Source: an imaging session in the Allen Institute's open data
# In a resting mouse, visual cortex is most active when the gratings pause

When this mouse sat still, its visual cortex was more than twice as active when a drifting grating failed to appear as when the grating was shown. Nearly half of the neurons preferred the empty grey screen, and in the main input layer of primary visual cortex two-thirds did. When the mouse ran, most of the population's excess disappeared.

A large response to a missing stimulus invites the reading that cortex has noticed a broken prediction. Here it looks more like a rebound, which starts after every grating and is normally cut short by the next one. Its size depends on the animal's state and on the recent pattern of stimulation. The same rebound helps to explain why a rare grating is followed by a lull.

## The circuit and the experiment

Primary visual cortex (V1) receives signals from the thalamus chiefly in layer 4. From there they pass to layers 2/3 and 5 and on to higher areas, including the neighbouring lateromedial area (LM). At each stage a large pattern recruits inhibition as well as excitation, so more stimulation need not mean more firing.

The mouse, a male aged 102 days, expressed the calcium indicator jGCaMP8s broadly in neurons and concentrated in their cell bodies. Excitatory and inhibitory cells cannot be told apart here. Two-photon imaging followed 1,303 V1 neurons and 833 LM neurons for 73 minutes, about 9.5 times a second, at four depths per area. The V1 depths were 67, 181, 305 and 401 µm. Judging by depth and cell size, these are the top of layer 2/3, deeper layer 2/3, layer 4 and upper layer 5. Activity is given as the percentage rise in fluorescence above baseline (ΔF/F), and ± marks the standard error across trials.

The mouse had no task. Large drifting gratings appeared for 0.37 s, separated by 0.33 s of grey. In a 27-minute oddball series, 94% of them drifted in one direction, called 0°. The rest were rotated by 45° or 90°, held static, or omitted, 35 times each. Before and after came a shuffled series with the same rhythm, in which 14 directions, the static grating and the omission were equally likely. Later stimuli included back-to-back gratings, an irregular series with variable gaps, a patterned film, and small patches for mapping receptive fields.

The mouse ran for 68% of the session, with rests in between. The same stimuli could therefore be compared in both states.

## 1. At rest, the pause outdoes the grating

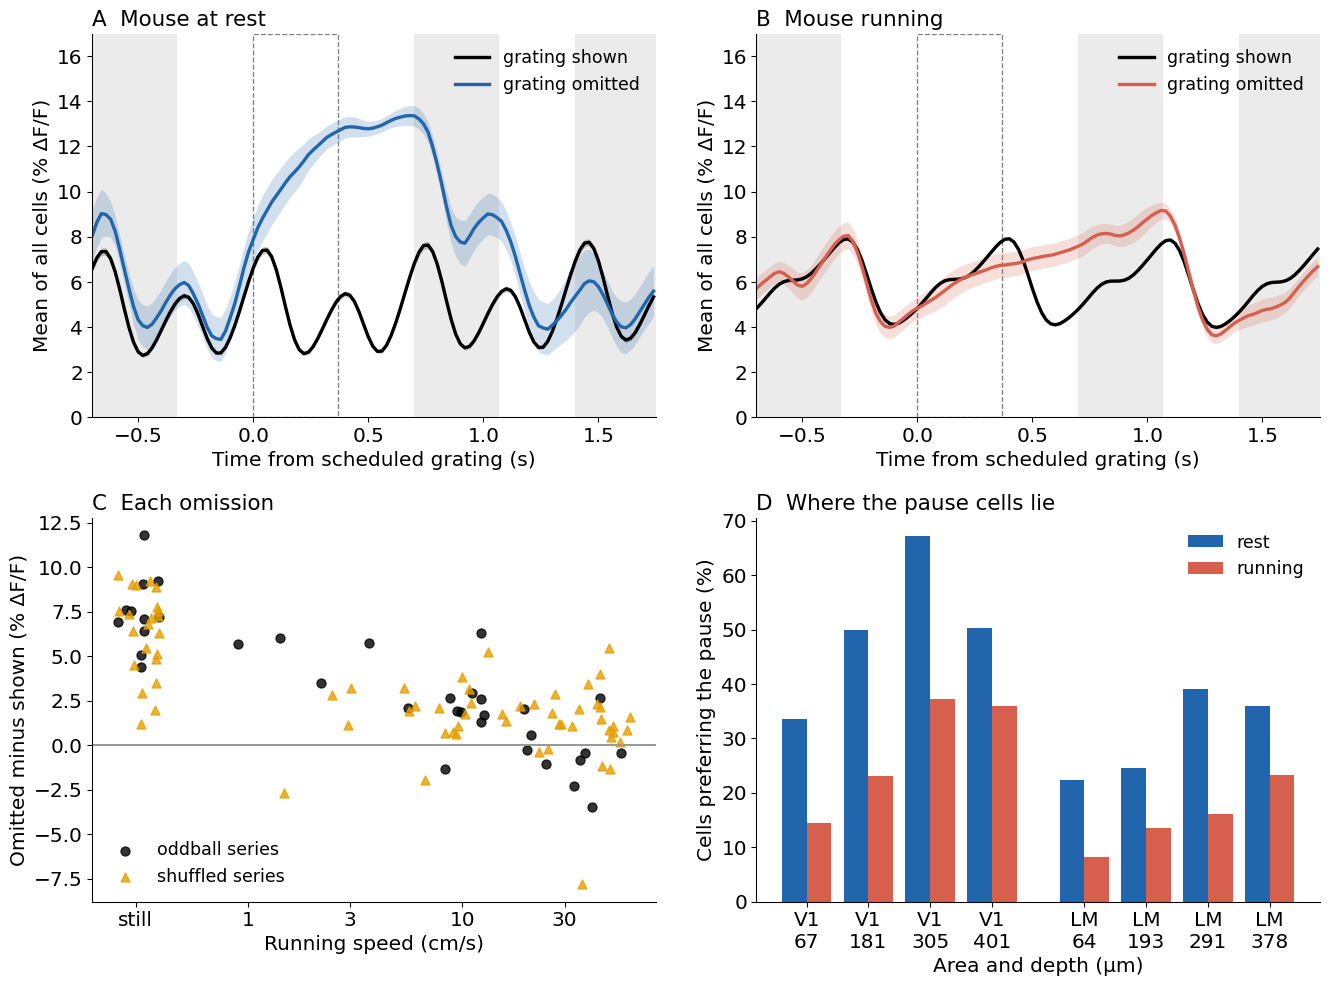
In panels A and B, grey bars mark gratings and the dashed box marks the one that was shown or omitted. At rest, population activity climbed during each gap and fell when the next grating arrived. If the grating was omitted, the climb continued. Activity averaged 11.9% ΔF/F during omissions, against 5.2% for neighbouring gratings, counting the following gap in each case. The excess appeared on all 34 resting omissions, spread over ten or more bouts of rest.

During running the figures were 7.0% and 5.7%. The excess thus shrank from 6.7 ± 0.4 to 1.3 ± 0.3 percentage points (panel C). Running changed both sides of the comparison, raising activity during the grating and lowering it during the pause.

Single neurons showed the same shift. At rest, 45% were significantly more active during an omission than during a typical grating, and only 10% showed the reverse. I call the first group pause cells. During running the two groups were balanced, at 24% and 25%.

Rest was more common late in the session, but that does not explain the effect. After the first 19 minutes, the excess was still 6.6 points at rest and 2.3 during running. Nor was it stray light from surrounding tissue. The signal was 2.6 times larger in the cell bodies than around them, and 38% of neurons remained pause cells with the surrounding signal fully removed. The pupil was about 40% smaller in area at rest, so locomotion cannot be cleanly separated from arousal.

A likely contributor is surround suppression, the reduction of a neuron's response by stimulation beyond its receptive field. Other work shows that it is strong in mouse V1 and weakens during locomotion (Ayaz and colleagues, 2013). It would make a screen-filling grating a poor stimulus at rest. It does not by itself explain why the pause is so active.

## 2. Pause cells are ordinary visual neurons, most common in layer 4

Pause cells made up 34%, 50%, 67% and 50% of V1 neurons from the shallowest depth to the deepest (panel D above). They were less common in LM, at 31% overall against 53% in V1. The layer 4 peak held among both rarely and frequently active cells. Within a layer, pause cells were scattered among the others without forming patches.

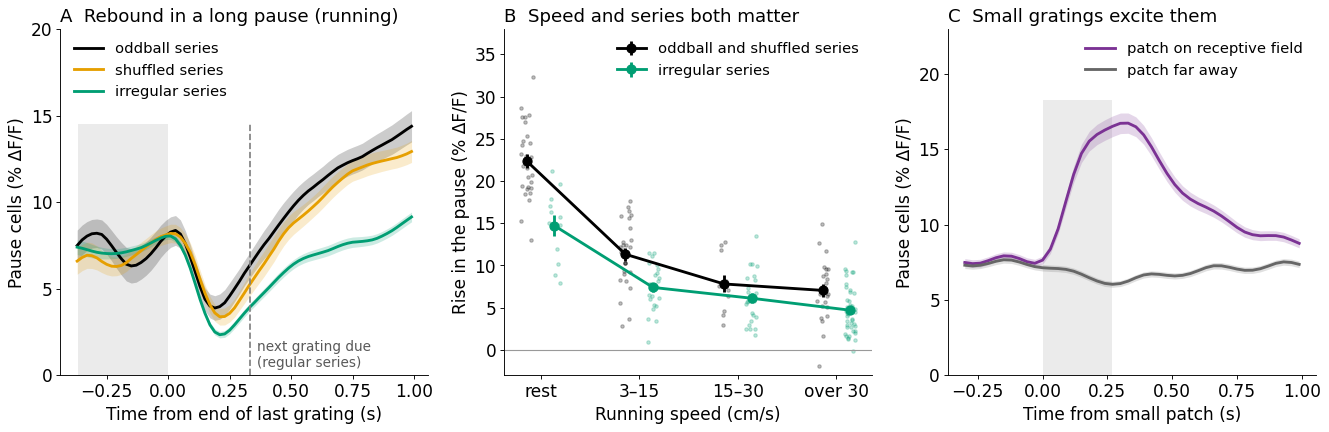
As a group, these neurons see well. A grating patch 20° wide, placed on a pause cell's receptive field, raised its activity to an average of 15.7% ΔF/F, compared with 6.5% for a distant patch (panel C). Receptive fields could be mapped in 56% of pause cells and 53% of other cells. Pause cells also followed the film as reliably as other neurons, and 26% were excited by their best direction of large grating.

Their activity in the pause was more than a return to normal. The nearest thing to a neutral baseline was a grey screen with only a distant patch on it. Relative to that, the common grating halved their estimated firing at rest and left it unchanged during running. An omission raised it about fourfold at rest and a little over twofold during running. This baseline came from later in the session, so the factors are approximate, but they suggest a real overshoot.

Grey-preferring responses are often associated with VIP interneurons, an inhibitory class that high-contrast gratings suppress (Millman and colleagues, 2020). Pause cells here are far too numerous for that, and most must be excitatory. Their concentration in layer 4 of V1 suggests an early origin, in the thalamus or in the local inhibition that thalamic input recruits. That is a guess, since neither was measured separately.

## 3. The rebound starts before anything is missing

After each grating ended, pause cells dipped to a minimum at about 0.2 s and then began to rise (panel A above). The next grating was not due until 0.33 s, and visual signals need further time to reach cortex. The rise therefore began before the cells could have any evidence of an omission.

The rarity of the omission and the predictability of the missing direction hardly mattered. Omissions were four times rarer in the oddball series than in the shuffled one, and only in the oddball series could the direction be predicted. Yet pause cells in the running mouse rose by 9.3 ± 0.8 points in the oddball series and by 9.0 ± 0.7 in the shuffled series. At rest, the whole population's excess was 7.3 ± 0.6 points in the oddball series and 6.2 ± 0.5 in the later shuffled one.

The rebound was not fixed, however. It shrank as the mouse sped up, from 22 points at rest to 11 at a slow pace and 7 above 30 cm/s (panel B). Long gaps in the irregular series produced a rise about a third smaller at matched speeds. The rebound was also missing from the session's first omission, 9 s after the gratings began, though within a minute it was near its usual size for that running speed.

A weaker rebound in the irregular series would fit a circuit that learns the rhythm. It would also fit adaptation, because that series delivered about 40% fewer gratings per second, and repeated suppression could raise the cells' excitability. Yet more stimulation did not simply mean more rebound. In the first minute of the irregular series, straight after five minutes of back-to-back gratings, the rise during running was only 3.0 points, against 6.5 afterwards. In other cortical areas, Huang and colleagues (2026) attributed ramps between stimuli to recovery from the last stimulus. This session cannot separate such recovery from learned timing.

## 4. Running speeds the visual response and quiets the top of cortex

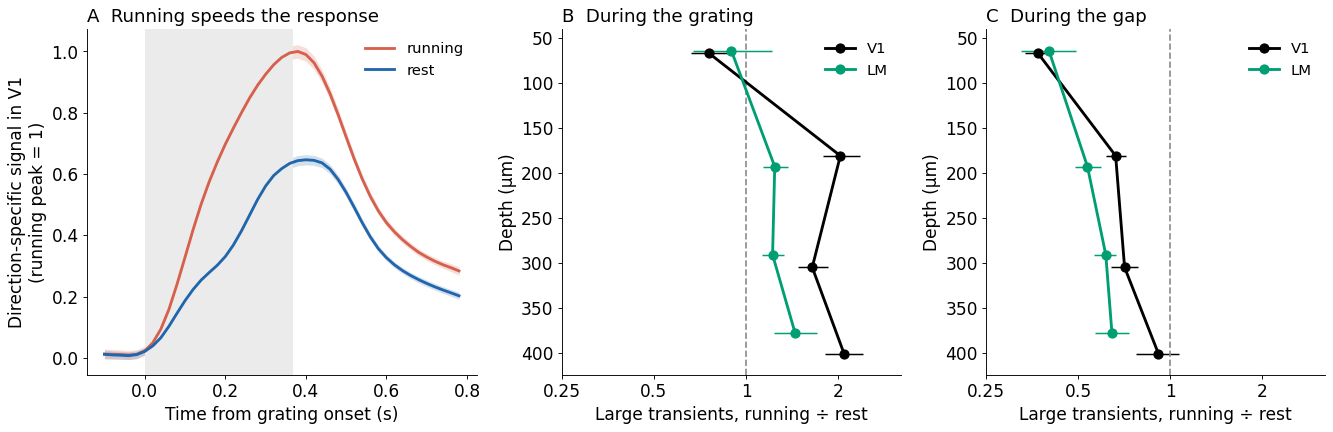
Running changed when the cortex represented a grating. In V1, the direction-specific part of the population response reached half its peak 154 ms after onset during running and 206 ms after onset at rest (panel A). LM behaved similarly, at 156 and 200 ms. These times include the indicator's own delay. The V1 peak was also about a third lower at rest.

The resting cortex got there in the end. Activity in the first 200 ms identified which of 14 directions had been shown on 69% of running trials and 54% of resting trials, where chance is 7%. By the end of the grating, the figures were 98% and 97%. The delay at rest coincides with the fall in population activity just after grating onset. Stronger early inhibition could produce both.

Running did not simply turn activity up. Over the common grating and its gap together, it halved the rate of large calcium transients in the shallowest cells of both areas. It changed the rate by less than 20% at middle depths, and raised it by 41% in upper layer 5 of V1. The pattern persisted when the early, mostly running part of the session was left out. Movement of the brain is an unlikely cause, though it was not measured directly.

These totals hide a shift of activity from the gap to the grating (panels B and C, which allow 0.1 s for signalling delay and show 95% intervals). During the grating, running raised the rate 1.6- to 2.1-fold at the three deeper V1 depths, and less in LM. During the gap, it cut the rate by 29–46% at middle depths and by about 60% at the top. Only the shallowest cells lost in the gap without gaining during the grating.

Other work shows that running increases the responses of somatostatin interneurons to large stimuli (Dipoppa and colleagues, 2018). If their inhibition weighs most heavily on the shallowest cells, it could cancel the extra drive that running brings. This too is a guess.

## 5. Repetition weakens one response, and the orthogonal grating gains

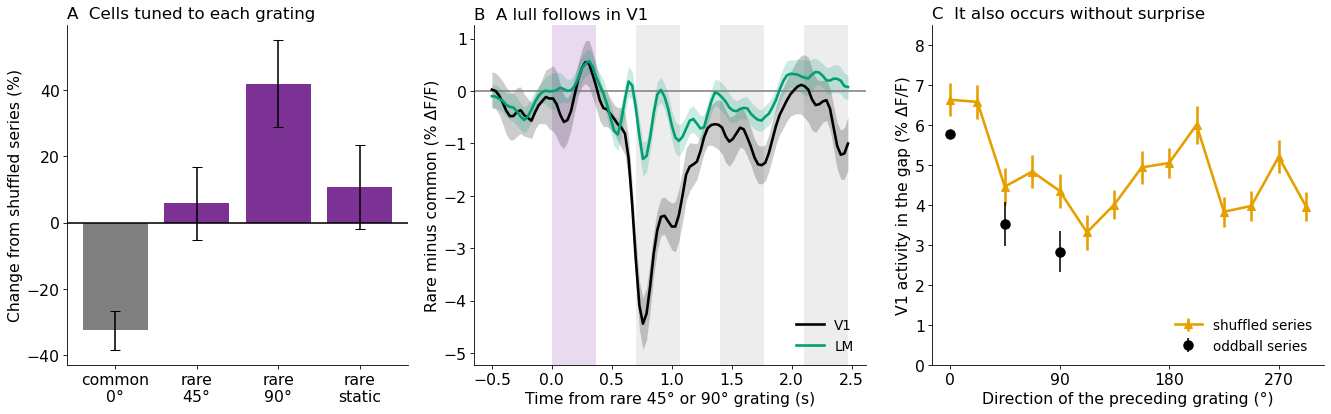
The classic oddball effects were present but selective. Panel A compares each grating with the same grating in the shuffled series, allowing for running and elapsed time; its error bars are 95% intervals.

Neurons tuned to the common grating responded 32% less when it was repeated. The loss was 26% during running and 51% at rest. It developed over roughly the first 60 presentations, or 40 s, whereas a single immediate repeat in the shuffled series had little effect. More than 2,000 repeats left no clear lasting deficit in the shuffled series that followed.

Neurons tuned to the 90° grating responded 42% more when it was a rare interruption (95% interval, 29–55%). This gain was clear during running and uncertain at rest. About 9% of all neurons responded more to this oddball than to both the common grating and the same 90° grating in the shuffled series. The proportional gain was largest at the top of V1, where population activity rose 1.9-fold, but layer 4 also gained, by 1.3-fold.

The other oddballs were equally rare and gained much less. The 45° grating gained 6% and the static grating 11%, neither distinguishable from zero. Estimated firing did suggest a modest gain, of 14–21%, at 45°. The shallowest cells were the exception: in both areas, their activity for the rare 45° grating rose about 1.6-fold.

Electrical recordings have placed adaptation early in layer 4 and the extra response to oddballs later in layer 2/3 (Gallimore and colleagues, 2023, preprint). The shallow bias here agrees in part. The dependence on angle at greater depths also allows a simple mechanism. Cells tuned to 90° may be spared by the common grating, whereas in the shuffled series many neighbouring directions adapt them. Cells tuned to 45° would be partly adapted in both.

## 6. A rotated grating leaves a lull in V1

In V1 as a whole, the largest effect of a rotated oddball came after it had gone (panel B above). From 0.6 to 1.2 s after its onset, activity was 40 ± 5% below the level that followed a common grating. The drop was 54% in layer 4 and only 11 ± 4% in LM. It faded within about two seconds. It occurred in both behavioural states and was just as large when the eyes stayed steady.

Pause cells in V1 lost 59% of their activity, so the lull was largely a missing rebound. It also reached into the next stimulus. V1 neurons tuned to the common grating fired an estimated 21 ± 6% less to its first return. The interruption thus weakened their response instead of refreshing it.

About half of the lull needed no surprise. In the shuffled series, V1 activity in the gap was 33 ± 8% lower after 45° and 90° gratings than after 0° gratings (panel C), against 47 ± 7% in the oddball series. The 0° grating drove V1 harder and left more activity behind it, even when it was no more common than any other. Over the full 0.6 to 1.2 s, however, the drop in the shuffled series was only 22 ± 5%. The remainder may reflect rarity, or the fact that oddballs were followed by the heavily adapted common grating.

The size of the rebound over a whole omission did not depend on the preceding orientation. My guess is that orientation sets how long suppression lingers, and so how soon the rebound can begin. Whatever the cause, the state in which V1 meets a stimulus depends strongly on the one before.

## 7. A static grating comes to beat every moving one

The static grating was meant as a loss of motion, yet over both shuffled series it was the most effective grating. It drove the population to 9.4% ΔF/F, against 6.2% for drifting gratings on average and 8.0% for the best direction. It was the best of the 15 gratings for 22% of neurons, three times an even share.

This lead arose during the session; in the first shuffled series the static grating only matched the best moving ones. In the running mouse, it and the drifting grating of the same orientation gave 8.5% and 8.0% ΔF/F before the oddball series, and 12.3% and 7.8% afterwards. The change persisted at similar running speeds. Pause cells were about twice as likely as other neurons to favour the static version, 30% against 16%. A static pattern may excite cells at its onset and then sustain less suppression than a moving one. Long exposure to drift might widen that difference.

## 8. Most neurons carry visual information, but large events are sparse

Grating direction significantly affected 84% of neurons, counting graded suppression as well as excitation. In V1 this fraction rose with depth, from 59% at the top to 89%, 95% and 97%. O'Herron and colleagues (2020) reported a similar increase in responsiveness with depth. The film evoked repeatable activity in 95% of all neurons, so very few of the detected cells were blind.

Large transients, those exceeding five times a cell's noise, were nonetheless rare. The median neuron produced 3.5 a minute, and the middle 80% of cells ranged from 0.5 to 10. A typical one reached 90% ΔF/F and lasted about a quarter of a second at half height. They probably reflect bursts, with many single spikes falling below this threshold. Even at its best direction, the median grating-excited neuron produced one on only 15% of trials.

At rest, 5% of neurons produced a large transient during a common grating and the gap after it. During an omission, 11% did, including 19% of V1 layer 4. Even the strong pause response therefore involved large events in only a minority of cells on any one trial. Direction could be read almost perfectly because many unreliable neurons were pooled.

## What this session establishes

These results come from one mouse, with one field of view at each depth and no manipulation of the circuit. They show that the grey gap between gratings was an active period, shaped by behavioural state, by the last stimulus and by the recent pattern of stimulation. Inhibition and adaptation are plausible causes, but both are inferred. The clearest effect of rarity was the gain for the orthogonal grating. The large response to omissions depended much more on whether the mouse was resting than on how rare the omission was.

